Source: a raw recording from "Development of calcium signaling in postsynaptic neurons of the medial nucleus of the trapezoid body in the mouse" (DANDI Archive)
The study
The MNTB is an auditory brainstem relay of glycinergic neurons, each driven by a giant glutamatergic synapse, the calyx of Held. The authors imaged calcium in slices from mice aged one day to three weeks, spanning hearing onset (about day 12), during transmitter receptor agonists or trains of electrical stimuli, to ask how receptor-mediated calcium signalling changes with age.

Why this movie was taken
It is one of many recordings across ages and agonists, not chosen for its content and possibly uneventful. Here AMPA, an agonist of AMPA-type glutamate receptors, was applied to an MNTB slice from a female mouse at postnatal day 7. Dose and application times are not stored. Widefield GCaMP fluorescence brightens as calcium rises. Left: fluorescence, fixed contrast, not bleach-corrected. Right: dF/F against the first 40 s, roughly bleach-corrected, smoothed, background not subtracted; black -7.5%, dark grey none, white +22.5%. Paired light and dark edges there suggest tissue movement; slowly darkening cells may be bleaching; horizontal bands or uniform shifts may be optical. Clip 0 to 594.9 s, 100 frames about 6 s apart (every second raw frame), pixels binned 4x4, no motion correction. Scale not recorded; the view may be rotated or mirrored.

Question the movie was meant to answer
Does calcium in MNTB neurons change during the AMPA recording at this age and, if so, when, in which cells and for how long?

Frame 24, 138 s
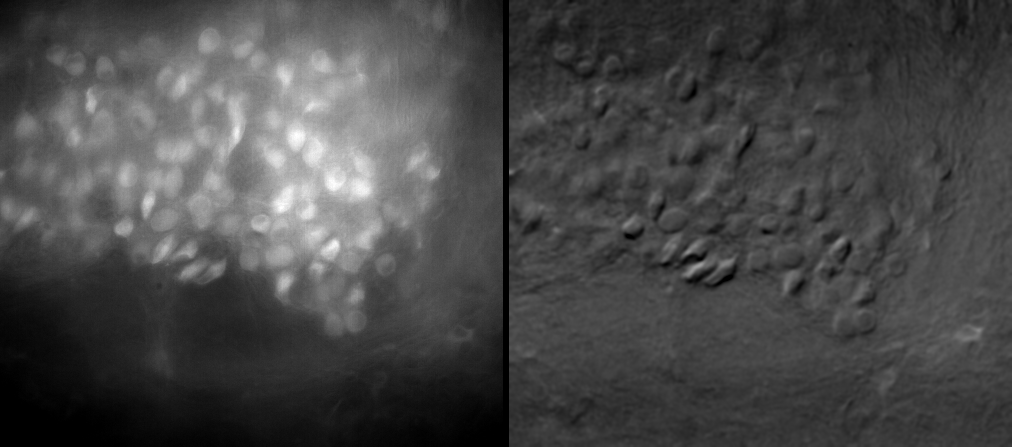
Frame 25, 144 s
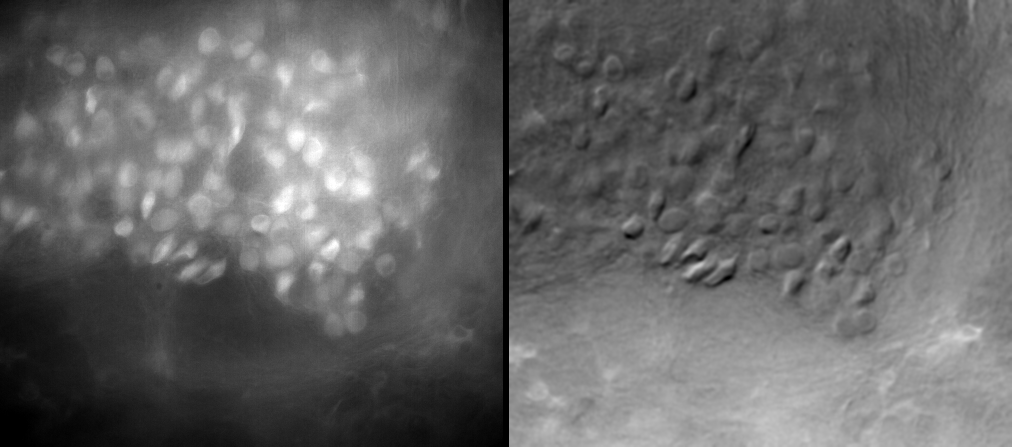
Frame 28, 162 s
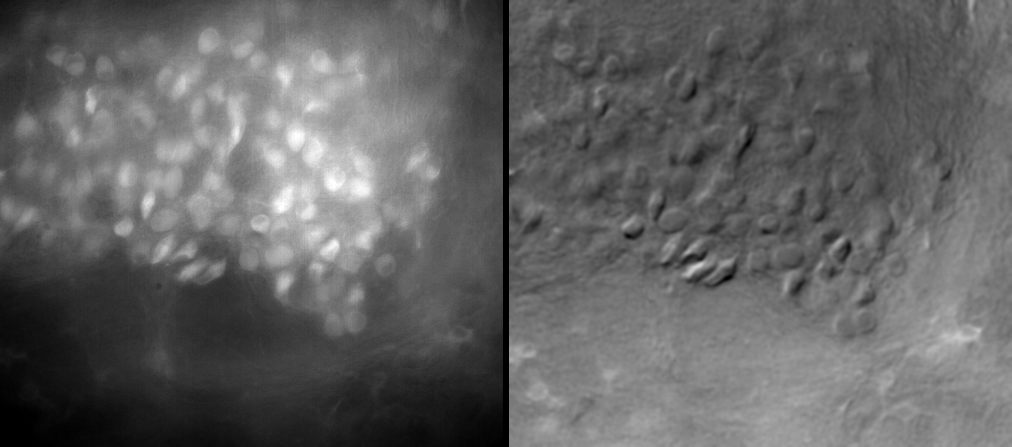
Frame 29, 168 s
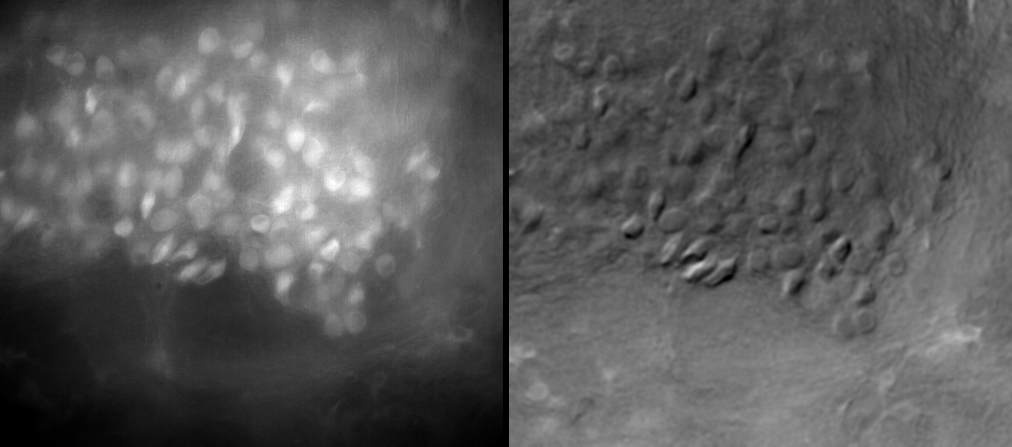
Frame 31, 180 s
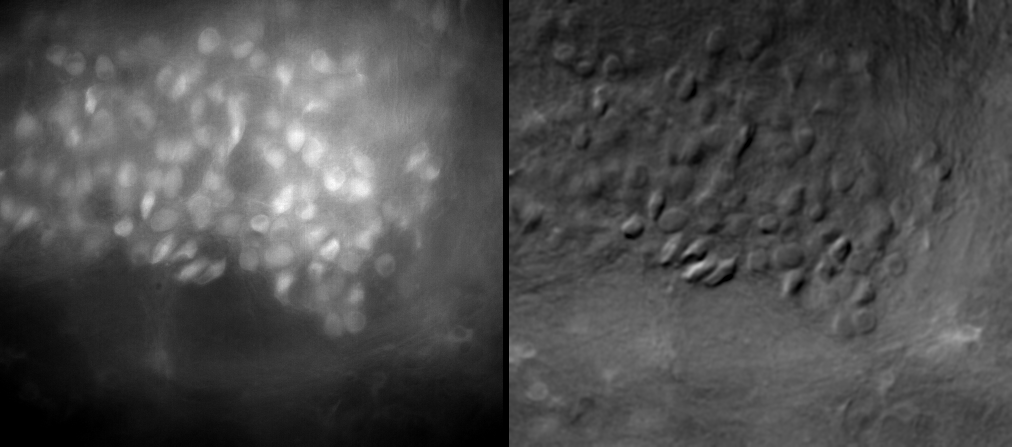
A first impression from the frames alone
The candidate AMPA response is larger and longer outside the MNTB than in its principal neurons. Seen: dF/F jumps across the field between 138 and 144 s, by about 8-10% in sparse tissue and about 2% over the nucleus. About ten soma-sized spots in the nucleus rise, mostly for 12-18 s, while outside cells stay raised for one to several minutes. Known: bath AMPA should depolarise principal neurons directly, so they would be expected to dominate. Inference: glia, axons or other neurons may carry most of the signal at this age and dose, or many bright principal cells are unresponsive. The application time is not stored, so AMPA is only the probable cause.

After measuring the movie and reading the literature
AMPA-recording signal larger outside an auditory nucleus
In one brain slice from a week-old mouse, calcium-sensitive light rose more in the tissue beside an auditory nucleus than over the nucleus itself, and about fifteen spots there stayed raised longer than the nucleus's own responding cells, but four other recordings showed the reverse regional pattern.

What counts against the strong reading comes first. No blocker, drug-free recording or cell marker can be tested here; the pattern repeats in 0 of 4 usable AMPA movies; and cell by cell the outside is not more responsive: 14 of 70 outside features and 17 of 102 nuclear somata rise above their surroundings (p=0.69), with equal absolute size among responders (28 v 31 units, p=0.54).

What stands is regional. The MNTB is packed with glycinergic principal neurons, and the source paper reports robust AMPA responses in them at P7, 16-23% per cell in its example. In this slice, between 138 and 144 s, fluorescence jumps by about 10-11% in dim tissue below the nucleus and about 2% over it. This is not only a small-baseline effect: corrected for fading, the dimmest quarter of the field rises 149 raw units, the brightest 73. In-plane movement at the step is under 0.1 pixel.

Subtracting each soma's ring leaves the median of 102 nuclear somata with no rise of its own. The ring's rise shrinks from the border inwards (rho -0.74) and follows the outside time course (r 0.76-0.94), as spilled light would, though a shared stimulus could do the same. Responding outside spots outlast nuclear ones: median half-decay 48-54 s (n=15) against 12-18 s (n=21), whichever of three baselines is used. Only 5-7 of 15 last a minute. Two outside places clearly start one frame early; that is too few to generalise.

The same regional measure in four other AMPA recordings, two at P7, finds the nucleus rising most. This checks the method and makes the present slice the exception. Their region traces begin rising at about 140-170 s too, so AMPA is the likely but unproved cause.

The first reader's interpretation divides. Glia are unlikely, as the indicator is driven by GlyT2-Cre and some sources look like neurons; this is inference. Axons and other neurons are plausible. Weak principal cells are supported. Their cause is untested: calcium-loaded neurons in neonatal slices offer a precedent, but bright or filled cells here respond no less, and earlier drug exposure or a lower effective dose remain possible.

The passages of the paper that I read do not report tissue outside the MNTB. What is left as new is one slice with a reversed regional pattern. A field with comparable outside tissue, sectioned optically, with DNQX and markers, would decide whether it is more than a poorly responding slice.

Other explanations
(1) General cell-type difference, neighbouring glycinergic neurons more AMPA-sensitive than P7 MNTB cells: about 15%. For: longer local rises; AMPA made only 1 of 4 P7 MNTB cells spike in the authors' patch recordings. Against: equal responding share and equal absolute local rise, 2 of 2 usable P7 recordings nucleus-dominant.
(2) Uneven or brief drug delivery from the lower right: about 10%. Fits the gradient and short response; deep nuclear cells nevertheless start within one 6 s frame.
(3) Glia: about 5%. GlyT2-Cre restriction and neuron-like shapes argue against; no marker tested.
(4) Axons or terminals: probably part of the diffuse signal; cannot by itself give the discrete cells. Not separable from out-of-focus light in widefield.
(5) Optical step: about 5%. Dark bands at top and bottom of frame 24 inflate a 24-25 comparison, but unbanded frames 25-27 v 19-23 keep the effect. A lamp step would scale with brightness; smooth stray light has no cell-shaped sources.
(6) Movement or focus: about 5%. xy shift under 0.1 px at the step; focus not measured directly.

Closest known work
PMC13679670 (opened): same dataset, drug, age; reports selected principal cells, not tissue outside. PMC11232372 (opened, keyword passages): in P8-12 neocortical slices calcium-loaded GCaMP-filled neurons do not join evoked activity; a precedent for bright unresponsive cells, but other region and stimulus, and no damage marker here. PMC12839610 (opened, keyword passages): a subset of hippocampal GABAergic neurons with calcium-permeable AMPA/kainate receptors responds earlier than others; other region and age, agonist domoic acid. PMC4114201 (abstract only): VNTB inhibits MNTB, so inhibitory neurons lie nearby. Left as new: a single-slice, region-level reversal with longer-lasting outside spots.

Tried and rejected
Small denominators: rejected for the regional step (absolute rise larger too), NOT rejected for the per-cell 75% v 15%, since absolute local rises are equal. Fading hiding a large nuclear rise: correction reaches only 73 units. Brightness or filled look predicting failure: no correlation. Earlier draft's 36-156 s outside duration used a flat baseline and hand-read extremes; three baselines give medians of 48-54 s. Two of the early features in a check (y334 x468, y337 x451) lie 17 px apart and may be one cell. The a check brightness mask misassigned outside cells; a hand-drawn border replaced it. Clearly cell-shaped outside sources were not separately counted from fibres. Other searches gave no direct precedent in the abstracts returned.
Could processing produce it? Per-pixel dF/F exaggerates dim regions, but the absolute step survives. One-in-two frames and 6 s spacing limit the 'early' claim; 4x4 binning and widefield mixing limit cell attribution; contrast clipping affects few pixels (about 1% at the dark end in frame 1).

